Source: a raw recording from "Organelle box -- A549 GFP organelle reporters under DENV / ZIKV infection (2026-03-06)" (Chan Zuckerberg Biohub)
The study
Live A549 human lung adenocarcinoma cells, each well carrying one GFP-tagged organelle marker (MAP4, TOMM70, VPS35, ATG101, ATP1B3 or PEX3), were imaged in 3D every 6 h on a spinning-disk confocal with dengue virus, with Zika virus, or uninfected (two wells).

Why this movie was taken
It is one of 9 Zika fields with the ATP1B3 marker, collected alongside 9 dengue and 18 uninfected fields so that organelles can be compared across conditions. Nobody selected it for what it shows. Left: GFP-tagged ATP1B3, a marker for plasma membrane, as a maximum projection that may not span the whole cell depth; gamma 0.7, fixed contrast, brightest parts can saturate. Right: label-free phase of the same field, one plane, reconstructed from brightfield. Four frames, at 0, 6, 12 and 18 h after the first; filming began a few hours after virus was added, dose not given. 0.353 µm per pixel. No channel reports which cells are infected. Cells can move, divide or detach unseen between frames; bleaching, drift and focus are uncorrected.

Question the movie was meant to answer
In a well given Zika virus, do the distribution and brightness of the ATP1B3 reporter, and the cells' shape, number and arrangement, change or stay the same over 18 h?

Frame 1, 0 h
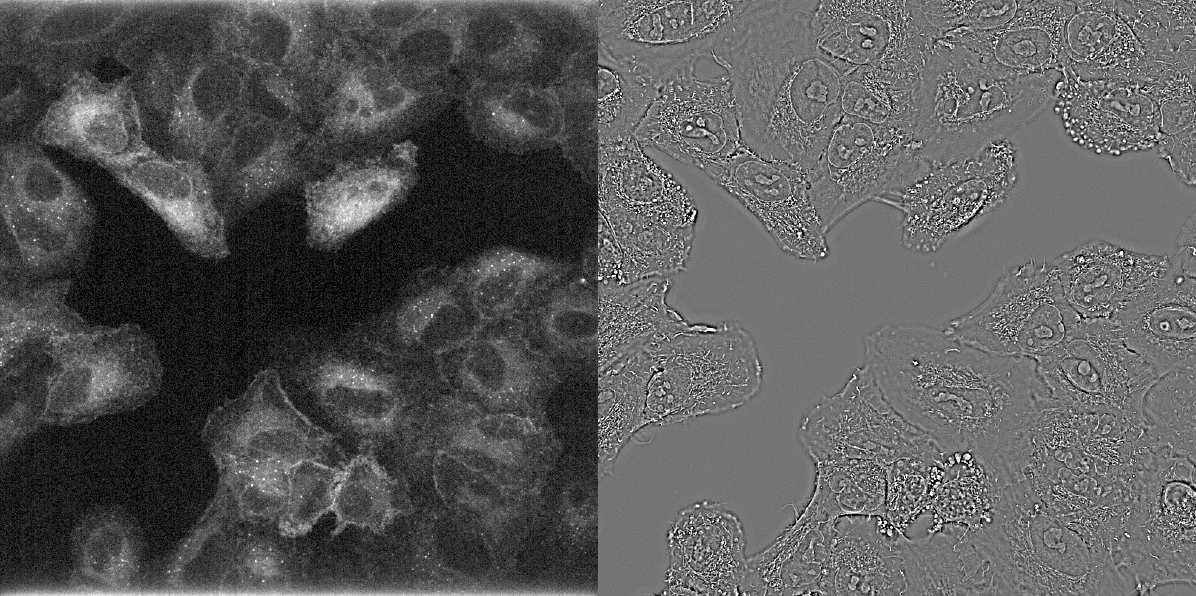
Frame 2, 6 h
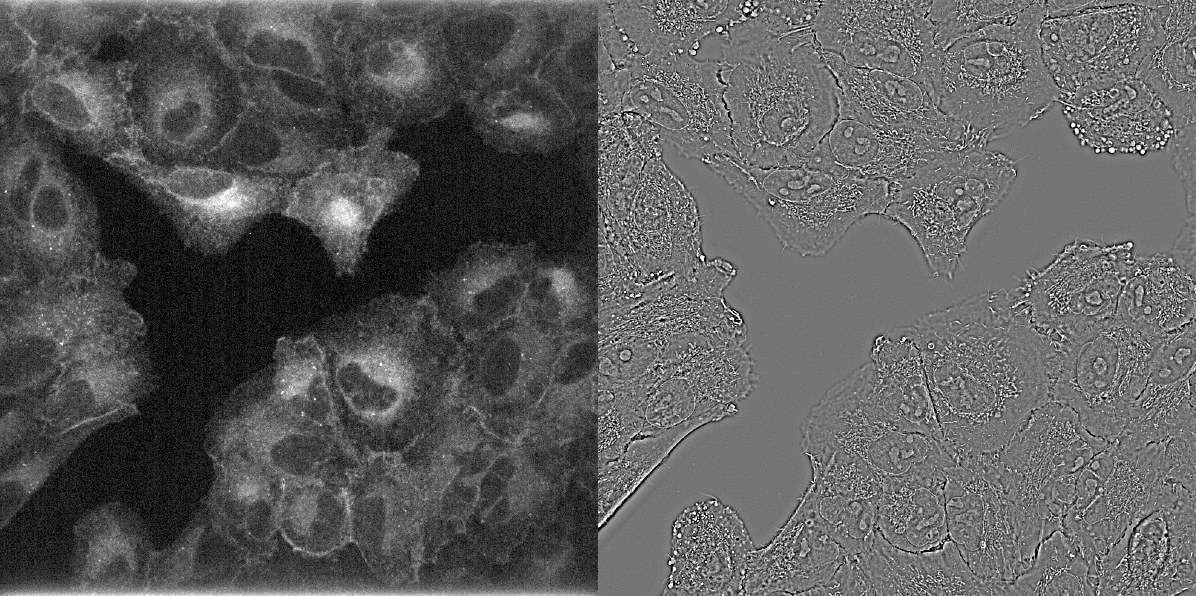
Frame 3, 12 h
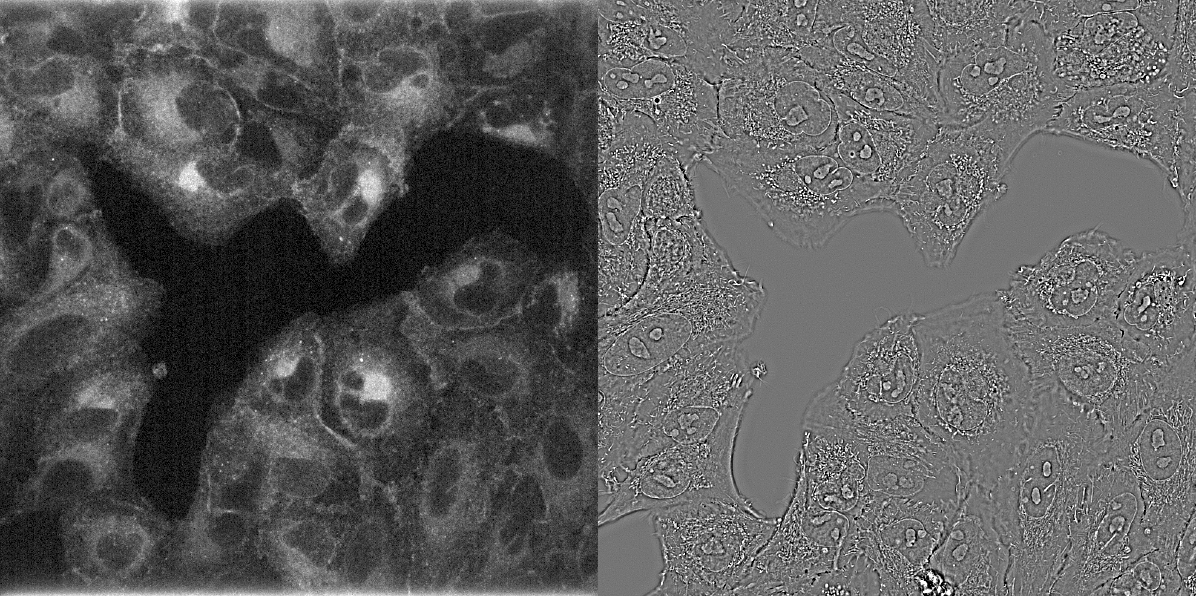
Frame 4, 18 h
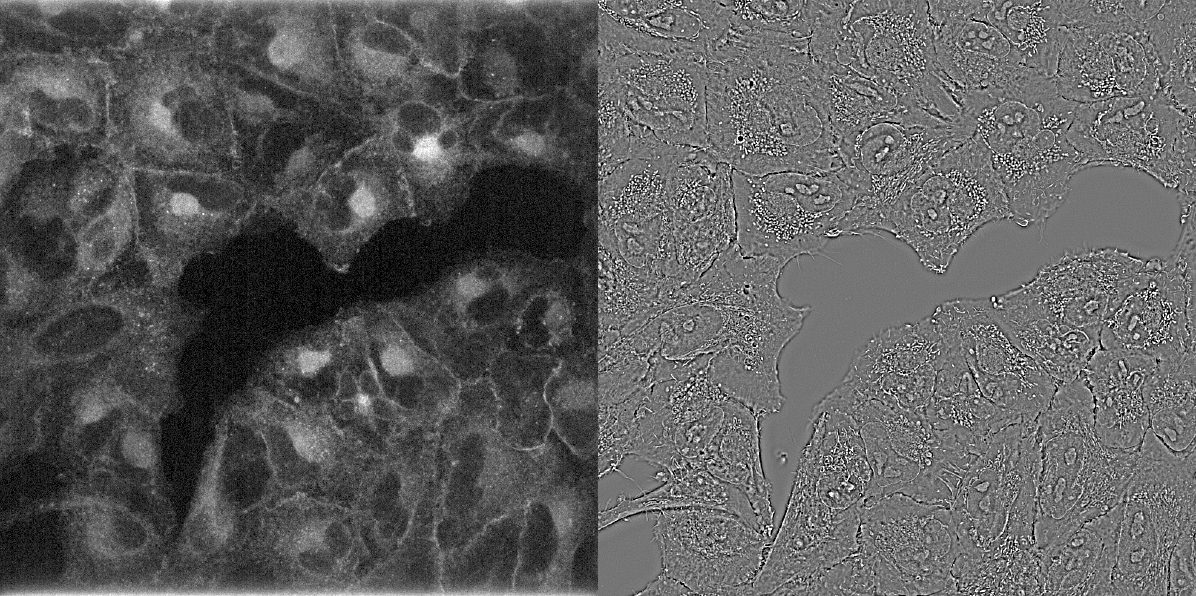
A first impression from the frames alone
A plasma-membrane pump subunit collects in compact, smooth-edged juxtanuclear masses in a growing number of cells. ATP1B3 goes from broad perinuclear haze to soft patches at 6 h, bounded masses about 10 µm across in the gap cells at 12 h, and pools in about twice as many cells by 18 h. By the notes' automated criterion the field holds about 3, 7, 9 and 19 pools at the four times. Late pools are also common in two other Zika fields (10 and 14), weaker in a dengue field (6) and rare in two uninfected fields (1 and 3). Zika is known to gather ER beside the nucleus, so β3 held in that ER is the leading inference. If so, an ordinary surface-protein reporter could mark infected cells live without a viral label. Packed Golgi or recycling endosomes could look the same. The staggered onset suits infection maturing cell by cell, or secondary spread.

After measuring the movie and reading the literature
Zika cells gather a pump subunit beside nucleus
After 18 hours, lung cells in two Zika fields and, less strongly, two dengue fields held compact masses of a surface-pump subunit beside the nucleus that were not clearly seen in two uninfected fields; they probably lie in membrane packed together by the virus, but no viral marker tests this.

What could not be tested comes first. No channel shows virus, ER or Golgi; each virus has one well; scoring was by one reader who had seen the fields. The cause is therefore inferred.

ATP1B3, the β3 subunit of the sodium pump, marks the plasma membrane, but these A549 cells also show a soft juxtanuclear haze. In the main Zika field it becomes compact bodies about 10 µm across by 18 h. All four positions measured from 0 to 18 h shrink, from 110-170 to 70-89 µm², though not steadily (one reaches 226 at 6 h). Core brightness falls after 6 h in four of five and rises in one, so compaction explains more than net gain.

Automatic counts rise in the main movie but separate conditions poorly: at one setting an uninfected field reaches 10 at 12 h against 8 in Zika. I could not reproduce 3, 7, 9, 19. In shuffled crops with labels hidden, clear masses were 0/48 at 0 h. At 18 h they were 11/16 in two Zika fields, 7/16 in two dengue fields and 0/16 in two uninfected fields; two uninfected crops were called possible.

Phase gives a second channel. In uninfected crops GFP haze overlies granular organelles; in the Zika crops shown, granules ring a smooth core. Smooth cores at 18 h number 18/25 in Zika, 10/24 in dengue, 1/18 in uninfected, and none at 0 h. Against this, only 2/26 Zika candidates are smooth at 12 h, when GFP masses are already visible. The phase sign comes late, leaving room for a different early compartment. Maximum projection hides depth and could merge overlapping structures, but it was the same for all conditions and does not touch the phase image.

The best explanation is the flavivirus replication compartment, ER gathered beside the nucleus (0.75). The nearest paper opened shows such masses of 50-300 µm² in live Zika-infected HeLa cells, with viral proteins and dsRNA, and the like in dengue (PMC10754076). JEV convoluted membranes have already been seen live in phase (PMC11496782). Packed Golgi or recycling membrane is the main rival (0.15).

Trapping of β3 is not shown: reporter already in the secretory pathway would brighten when its membrane is packed. The junction index is flat in both Zika fields, falls in one dengue field and rises in the other. Use as a live infection mark is untested, and the mass does not tell Zika from dengue.

The structure and its phase sign are known. What remains is a surface-pump reporter in that probable structure, not found in print. NS3 or dsRNA with ER and Golgi markers, scored per cell, would decide it.

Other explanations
1. Compacted Golgi or recycling endosomes carrying the reporter (0.15). For: position, a haze present from the start, and masses seen in GFP at 12 h before phase is smooth. Also, JEV phase work found no phase feature for Golgi (PMC11496782), so a smooth core does not exclude it. Against: a solid 9-11 µm body; Golgi barely visible by EM in Zika-infected glioblastoma cells (PMC8435300, abstract only). Not testable here.
2. Crowding or culture age (0.04). Against: uninfected fields are as full at 18 h (foreground 0.84, 0.73; Zika 0.74, 0.71) with 0/16 clear masses and 1/18 smooth cores. For: the uninfected brightest-pixel roughness also drifts down (1.21 to 1.11, 1.19 to 1.09).
3. GFP-fusion aggregate or aggresome from stress (0.04): position fits; not testable without markers.
4. Imaging or well effect (0.02). Maximum projection could brighten overlapping structures and hide depth, and it cannot tell a solid body from a sheet; but it was applied to all conditions and cannot alter the separate single-plane phase image. Phase and GFP may not be at the same depth. No frame averaging was involved; saturation is small.
5. β3 actively held by viral proteins or by EMC shared with viral NS4A/NS4B: a mechanism within the best explanation, untested.

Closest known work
Nearest: PMC10754076 (opened in passages). Same: compact perinuclear mass of similar size and timing, live, in Zika and dengue, with NS proteins and dsRNA. Differs: HeLa, a purpose-made ER marker. Left as new: a surface-pump subunit reporter in what is probably that structure, with paired phase, in A549.
PMC11496782 (opened in passages): live label-free phase shows convoluted membranes in JEV-infected Vero cells, checked with NS3 and KDEL. Differs: JEV, no surface protein. So the phase sign itself is not new.
PMC9640912 (opened in passages): perinuclear ER signal grows in live dengue-infected cells over 20 h, with an engineered infection reporter.
PMC7363852 (opened in passages): Na+/K+-ATPase inhibitors block Zika; no pump localisation seen in the passages read.
Abstracts only: PMC7708840, PMC5915449, PMC8435300, PMC11915877 (ER or factory remodelling); PMC6521869 (EMC colocalises with dengue replication organelle); PMC9456234 (ATP1B3 nearly absent in Emc10-knockout sperm).
No paper found showing ATP1B3 or another Na,K-ATPase subunit in the Zika/dengue compartment (title/abstract searches of open papers only).

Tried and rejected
Percentile-background blob detector: missed the brightest masses and fired on uninfected haze. Radial-ray detector: caught the gap cells, but loose settings gave 23-43 hits per uninfected frame, on junctions and cell edges too; used only to propose candidates. Whole-field roughness of the brightest 3% of GFP pixels fell in the main movie (1.20 to 0.92), DENV_4 (1.16 to 0.90) and slightly in DENV_0 (1.06 to 0.98), rose at 12 h in ZIKV_4 before returning (1.07, 1.04, 1.24, 1.01), and fell a little in uninfected fields too (1.21 to 1.11, 1.19 to 1.09), so it does not separate conditions cleanly. Loss of the surface pool: not seen in Zika fields, but the junction index fell in DENV_0 and rose in DENV_4, so unresolved. Secondary spread versus staggered maturation: not separable with four frames and no infection marker. Nuclear indentation was seen by eye, not measured.

